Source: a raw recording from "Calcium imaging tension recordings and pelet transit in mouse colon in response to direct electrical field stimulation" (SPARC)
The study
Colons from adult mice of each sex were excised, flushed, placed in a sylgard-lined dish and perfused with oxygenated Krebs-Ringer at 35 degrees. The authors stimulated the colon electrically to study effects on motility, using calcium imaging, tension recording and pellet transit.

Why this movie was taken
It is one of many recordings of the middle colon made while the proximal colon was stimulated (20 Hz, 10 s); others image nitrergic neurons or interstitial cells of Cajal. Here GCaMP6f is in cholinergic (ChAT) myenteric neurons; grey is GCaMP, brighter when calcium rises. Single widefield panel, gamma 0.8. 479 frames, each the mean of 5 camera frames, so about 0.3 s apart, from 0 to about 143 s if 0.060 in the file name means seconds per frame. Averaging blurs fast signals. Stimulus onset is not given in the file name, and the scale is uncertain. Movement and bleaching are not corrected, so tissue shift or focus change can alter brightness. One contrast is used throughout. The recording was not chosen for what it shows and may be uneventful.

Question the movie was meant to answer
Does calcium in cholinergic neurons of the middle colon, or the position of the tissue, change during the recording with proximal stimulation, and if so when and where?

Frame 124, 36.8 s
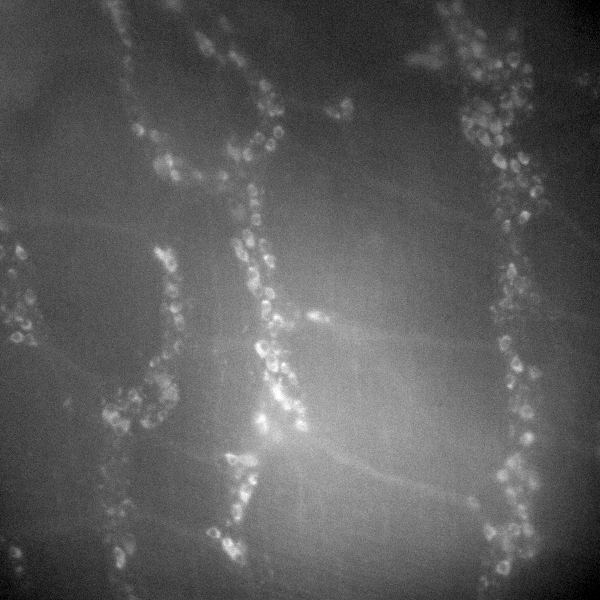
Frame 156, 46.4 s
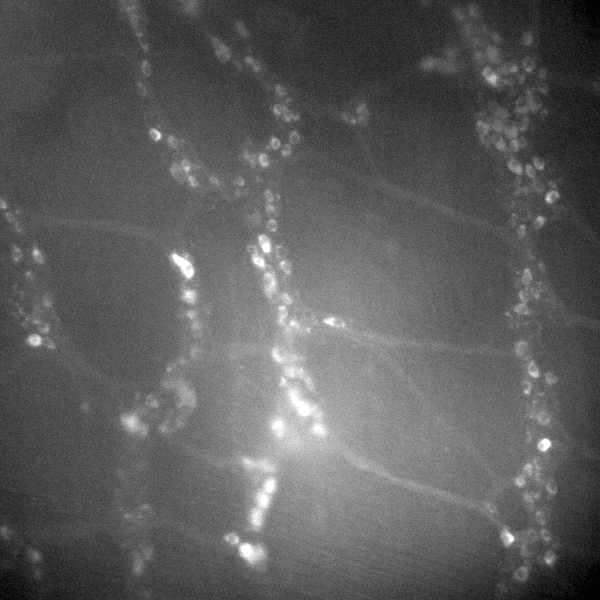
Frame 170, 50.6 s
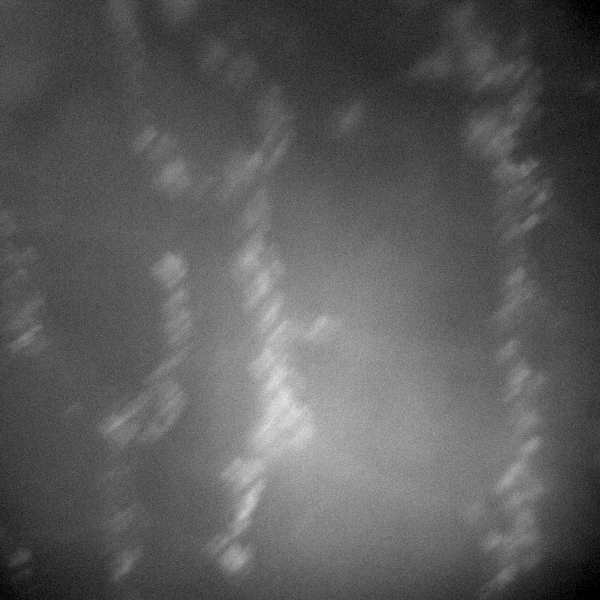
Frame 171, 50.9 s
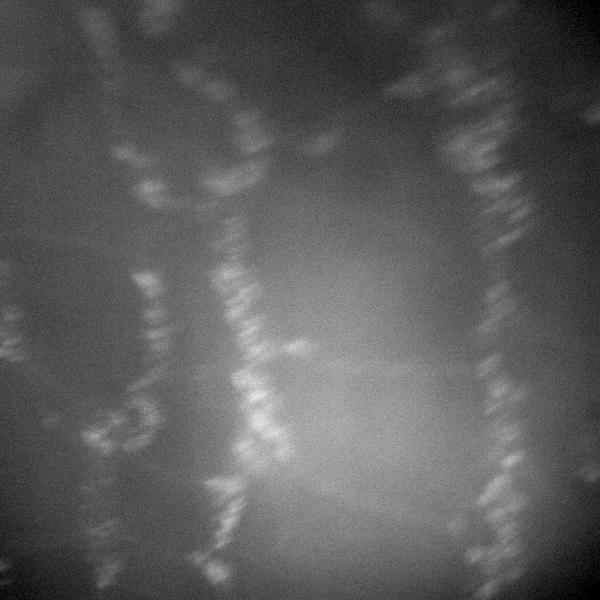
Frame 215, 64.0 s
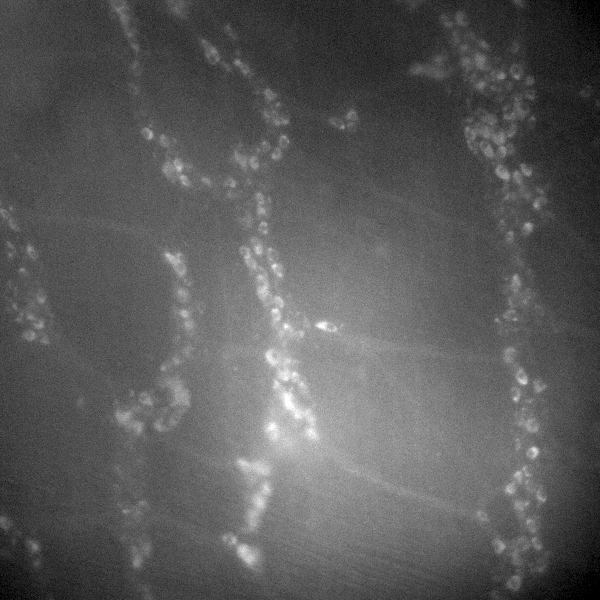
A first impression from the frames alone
The third, post-activation pull takes a different path from the smaller pulls. The notes group all six events as leftward pulls, but their directions along the ganglia differ. In the first, second and sixth pulls the somata streak and the elongated neuron travels left and toward the upper end of the rows. The fifth goes left and only slightly up, and the fourth is nearly flat. In the third, streaks at 50.6 s lie on the opposite diagonal, and by 53.0 s the neuron has moved left and clearly toward the lower end. This suggests a mechanically different event: another contracting site, another muscle layer or the addition of local circular contraction. It supports an evoked third pull more directly than size or timing alone.

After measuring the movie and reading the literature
Large evoked colon contraction moves differently from small twitches
In this one recording of mouse colon, the single big movement after the nerve-cell calcium rise pulls left and downward while the rows of nerve cells shorten, whereas the five smaller pulls end left and upward or flat; this fits a strong ring-muscle contraction of a kind already described, but the direction difference does not repeat reliably in other recordings.

What is missing comes first. No unstimulated recording, muscle signal or tension record is available, so the cause of the odd path is untested. The direction difference is not general: of four other trackable movies only one, poorly tracked, shows a similar divergence, and in two the large movement runs within ten degrees of the earlier motion.

Within this movie the first reader saw correctly. One of six leftward pulls, the one after the calcium rise, goes downward: eleven landmarks move -116, +40 px, against left and up in pulls 1, 2 and 6, slightly up in pull 5 and flat in pull 4. Streaks in frame 170 lie at +51 degrees; those in the other pulls' main movement lie at -5 to -50. The path is a loop, diagonal at first, then flat, then down again. Averaging five frames creates the streaks but not the landmark path, and an affine fit leaves the centre shift in place.

The rows of ganglia, which run round the gut, also shorten by about a tenth. A synthetic 8% shortening, sharp or blurred, was recovered to within 0.2 percentage points, so uniform blur does not explain it; tilt may contribute. In other movies the shortening exceeded the pre-event range in one of two that could be used. A circular-muscle component is therefore the likeliest reading here, but inferred.

Direction is not better evidence of an evoked event than size or timing. Pull 2, before the calcium rise, begins with a smaller downward movement and 2.5-6% shortening, and downward shifts or shortening also occur without pulls. Timing is stronger: in five of five neuronal movies contrast rises at frames 123-128 and a large movement starts at frames 165-186.

PMC11937701 matches the experiment, though the record does not name it. It stimulates 30 s into 2-minute, 20 frame/s videos. The frame total fits that rate, so the nominal times may be 20% too long and the pull would start about 12 s after stimulation began, just after it ended, as in 11 of 16 published cases. The paper separates small phasic movements in both directions from large neurogenic ones and describes a trajectory tied to longitudinal and then circular muscle calcium. PMC4639702 plotted longitudinal and circular displacement separately.

So this is one real instance of a known distinction. What is left as new is the opposite vertical sign of one pull in one field.

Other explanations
1. Same mechanism but larger, with the path bent by pins, tissue edge or contraction focus (about 30%, may contribute). For: in other3 and other4 the large movement lies within 10 deg of the earlier axis, and other4 shows no clear extra shortening; pull 2 has a smaller downward, shortening phase. Against: opposite vertical sign from the first frames and about three times the shortening of any other event in this movie.
2. Tilt or depth change as sole cause of path and shortening (about 8%; a contribution to the shortening is not excluded). For: strong defocus, residual up to 4.8 px; tilt can shorten one axis. Against: downward shift is present by frame 171, centre shift survives the affine fit, streaks agree. The synthetic control excludes uniform blur as the source of apparent shortening, not tilt.
3. Spontaneous contraction coinciding with the recording (under 5%). Against: the same frame window in 5 of 5 neuronal movies.
4. Tracking, splice, averaging or bleaching artefact (under 2%). Averaging five frames makes the streaks, but cannot make a continuous landmark path of over 100 px; gamma and contrast do not move landmarks. The excerpt does matter: one stimulus and six pulls were sampled.
5. Longitudinal muscle alone: does not readily explain shortening along the rows.

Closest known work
Nearest: PMC11937701 (opened). Same: preparation, stimulus, two movement classes, trajectory with a left, circular-muscle-associated contraction. Differs: no diagonal angle comparison and, in the parts read, no strain along the rows. Here I saw no distinct rightward pre-movement just before pull 3, only a slow rightward drift over the preceding seconds.
PMC4639702 (opened): undissected mouse colon, tracked nuclei, movement vector maps, longitudinal and circular displacement plotted separately for CMMCs and after elongation. Same measurement idea; no EFS and no comparison with phasic pulls in the passages read.
PMC5900429 (not opened, abstract opening only): strain mapping of gut wall.
Left as new: only the opposite vertical sign of 1 of 6 pulls in this field, and the size of the row shortening.

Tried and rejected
Whole-image registration gave the same signs but lost match quality during pull 3, so landmarks were used. Uniform scaling or blur as sole cause rejected. Uniqueness of downward motion rejected. Generality of the direction difference rejected. Row shortening tested in other movies with a synthetic control: 1 of 2 usable positive, other2 and other7 unusable. Checks failed and were rerun as 14 and 24. The Kit movie could not be tracked (dy 0 throughout) and is untested, not negative. Micrometre conversion was not relied on.

